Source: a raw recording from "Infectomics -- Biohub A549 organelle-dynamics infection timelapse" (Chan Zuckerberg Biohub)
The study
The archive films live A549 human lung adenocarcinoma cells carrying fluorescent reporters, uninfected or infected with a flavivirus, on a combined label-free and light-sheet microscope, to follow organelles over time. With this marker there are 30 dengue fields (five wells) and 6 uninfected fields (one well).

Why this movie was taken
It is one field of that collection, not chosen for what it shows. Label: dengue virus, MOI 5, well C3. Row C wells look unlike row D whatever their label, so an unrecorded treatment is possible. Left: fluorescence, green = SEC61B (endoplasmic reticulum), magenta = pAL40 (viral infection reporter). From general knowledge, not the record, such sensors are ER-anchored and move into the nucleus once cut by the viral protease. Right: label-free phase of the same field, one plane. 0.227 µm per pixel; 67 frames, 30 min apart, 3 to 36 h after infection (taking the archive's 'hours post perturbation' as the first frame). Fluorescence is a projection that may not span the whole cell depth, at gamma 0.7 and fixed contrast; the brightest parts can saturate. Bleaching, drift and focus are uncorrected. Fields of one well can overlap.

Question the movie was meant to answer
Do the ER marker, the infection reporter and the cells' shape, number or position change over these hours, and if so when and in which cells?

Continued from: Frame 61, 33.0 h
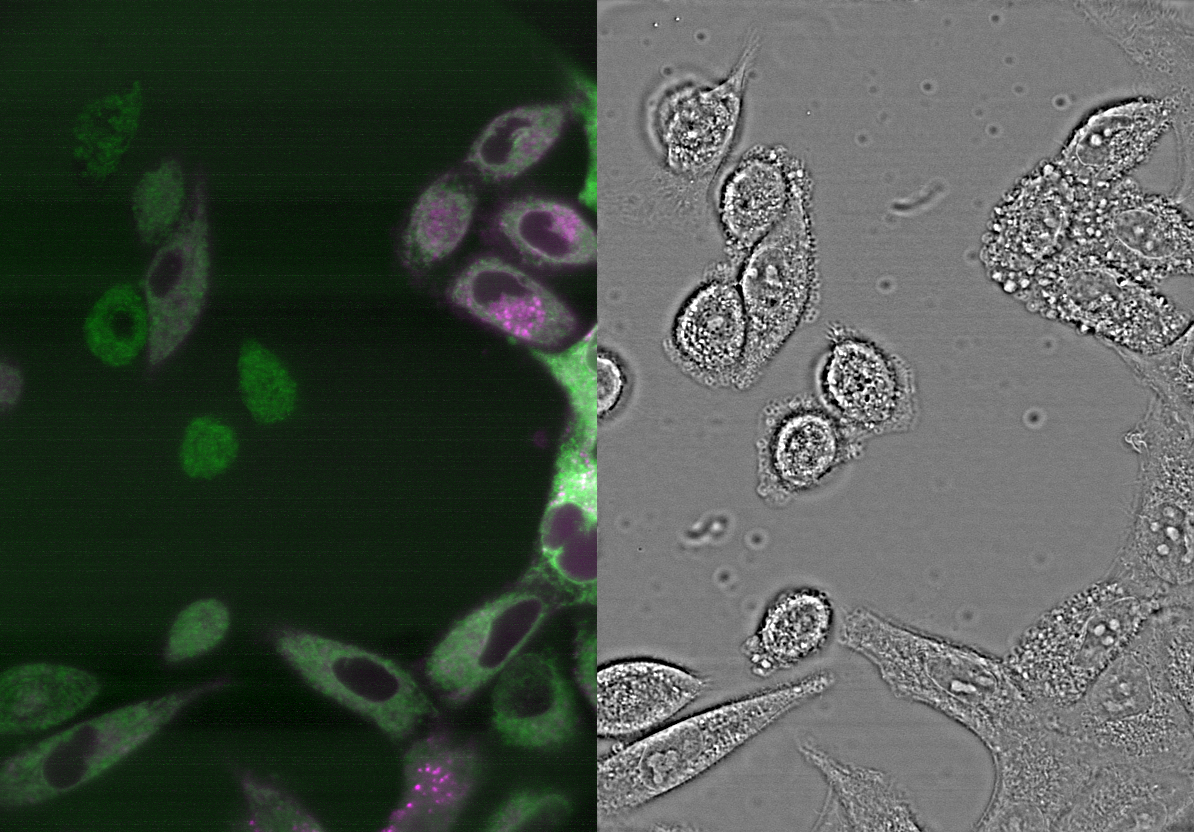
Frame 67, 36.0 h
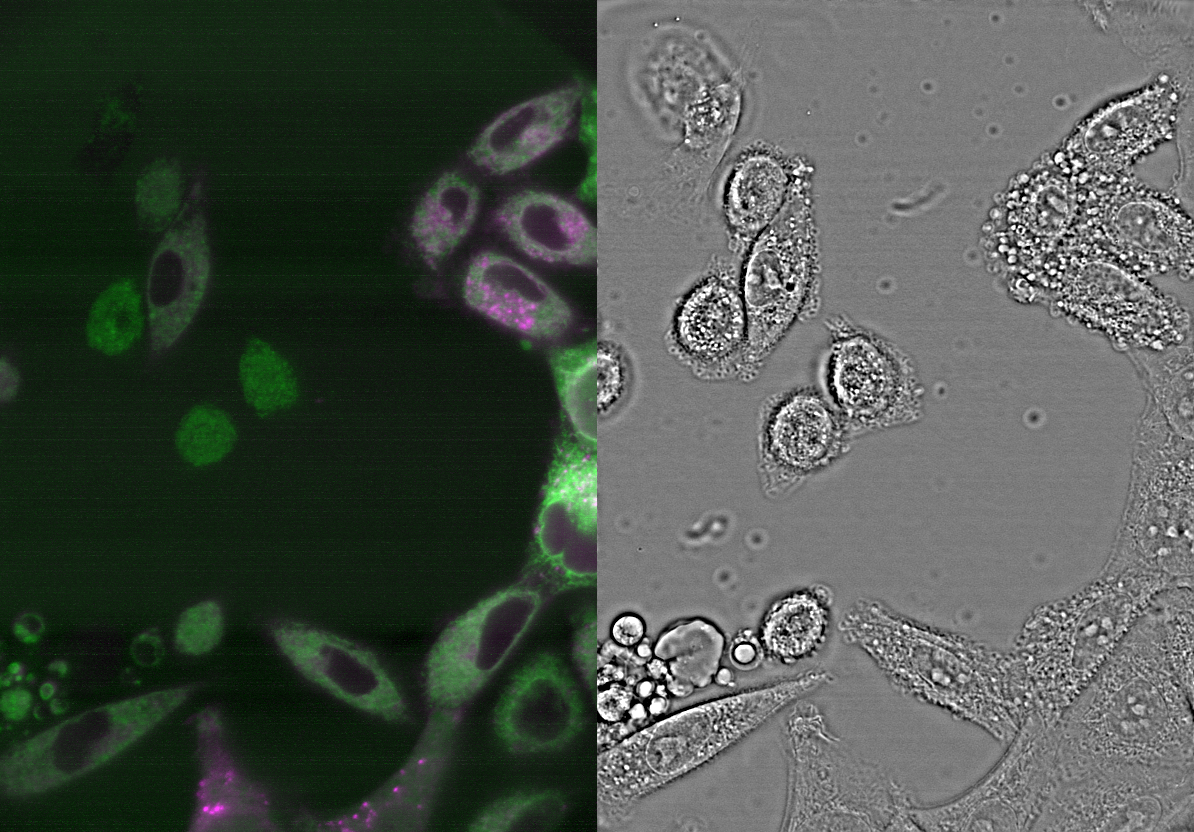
The SEC61B-expressing cell at the lower field edge dies, the clearest death so far. Spread at 33.0 h, it rounds into a smooth sphere by 33.5 h, holds that shape through 34.5 h, then breaks abruptly into many blebs by 35.0 h. By 36.0 h these are scattered as separate bodies, several ringed or filled by SEC61B, so fragmented ER goes with them. This resembles apoptosis, in which caspases drive actomyosin blebbing, although an hour as a smooth sphere also fits a cell that died in mitosis. Its spindle neighbour stays intact. Infection, failed mitosis or imaging stress could each be the trigger.

The upper SEC61B-only cell follows another path: its body swells and blurs in phase beside a granular remnant while SEC61B nearly vanishes. Swelling with detachment, and perhaps lysis, fits better than simple rounding.

In the daughter beside the older pair, the nucleus clears of pAL40 from 34.5 h, so overlying vesicles or ER, not nuclear entry, probably explain the 33.0 h signal. Clear nuclei hold about half the pAL40 of their cytoplasm, as at 3 h, and only the strongly expressing edge cell sits near parity. No nucleus clearly overtakes its cytoplasm by 36 h; cleavage remains undetected, without excluding infection.

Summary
SEC61B marks the ER membrane that dengue would use to make its proteins, while pAL40 should enter nuclei if the viral protease cuts it. Over 3–36 h, the ER mostly followed cell mechanics. It stretched as cells migrated, condensed when their rears released (8–9.5 h), and filled protrusions behind a SEC61B-poor leading membrane. SEC61B in the resident central cells halved by about 9.5 h and then fell slowly. Uninfected cells faded alike and a newly arriving cell was bright, so bleaching is the likeliest cause. Repeated rounding and respreading without division showed that contraction was often reversible.

Mitosis continued: the bright entering cell divided at 10.5–13 h, the migrating cell at 14.5–16 h, and the compact pair at 24–26 h and 27.5–30 h. One of the probable daughters seen at 3 h divided again at 28.5–29 h, a cycle of about 25–26 h. The central cluster instead became compact, and its lower SEC61B-only pair carried fluctuating vacuoles, in one cell from 5.5 h and in both by 16 h, with the large ones gone before 33 h. Late on, the upper SEC61B-only cell swelled and detached or lysed (32–36 h), and a cell at the lower edge fragmented by 35 h, resembling apoptosis.

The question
Largely answered for this field. Shape, position and number clearly change (8.5, 14.5, 21.5, 36 h), through migration, divisions, entry and exit, and two probable deaths. The ER marker reorganises with cell shape and mitosis, and fades as it does without virus. The infection reporter does not move into nuclei: nuclear pAL40 stays near half of cytoplasmic level from 3 to 36 h, as in two uninfected fields, and the strongest expresser only reaches parity without rising. This negative is meaningful, because the same reporter works in two row D fields labelled with the same virus and dose. In one, half the measured nuclei were at least 1.5 times brighter than cytoplasm by 11.5 h and over 90% from about 16.5 h; the other passed half by about 12 h. A related reporter moves from about 8 h (PMC9640912). So these reporter-expressing cells show no protease activity of that size. SEC61B-only cells cannot report. Whether infection failed, was blocked or stayed low cannot be told, so the changes here cannot be assigned to dengue.

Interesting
1. Row C and row D differ in the reporter, not only in appearance. This field and a second dengue-labelled row C field (C4) showed no nuclear pAL40, like uninfected C2, while both row D fields did. An unrecorded treatment that blocks entry, replication or protease, or a failed infection, could explain it. The contrast is fairly sure, its cause unknown. Check the plate map, then stain NS3 or viral RNA. SEC61B-poor, pAL40-bearing ruffles (7, 9.5, 16 and 25 h) suggest some reporter lies outside the ER, which may set the baseline haze; similar pAL40-rich tips occur in C2.

2. The six central-cluster cells showed no division in 33 h, while cells elsewhere divided. Two of the six express pAL40, and two mobile pAL40 cells also did not divide while in view, so reporter status does not explain it. Arrest, clonal difference or chance in a small sample could. Track lineages across wells with a cell-cycle reporter.

3. Vacuoles in the lower SEC61B-only pair excluded SEC61B, enlarged and receded. They may be swollen endosomes or macropinosomes. An uninfected well and the C4 field carry similar bodies at 3 h, so infection need not cause them. Vacuolation is fairly sure, its identity uncertain. Use dextran uptake and LAMP1 or Rab markers, with untreated wells.

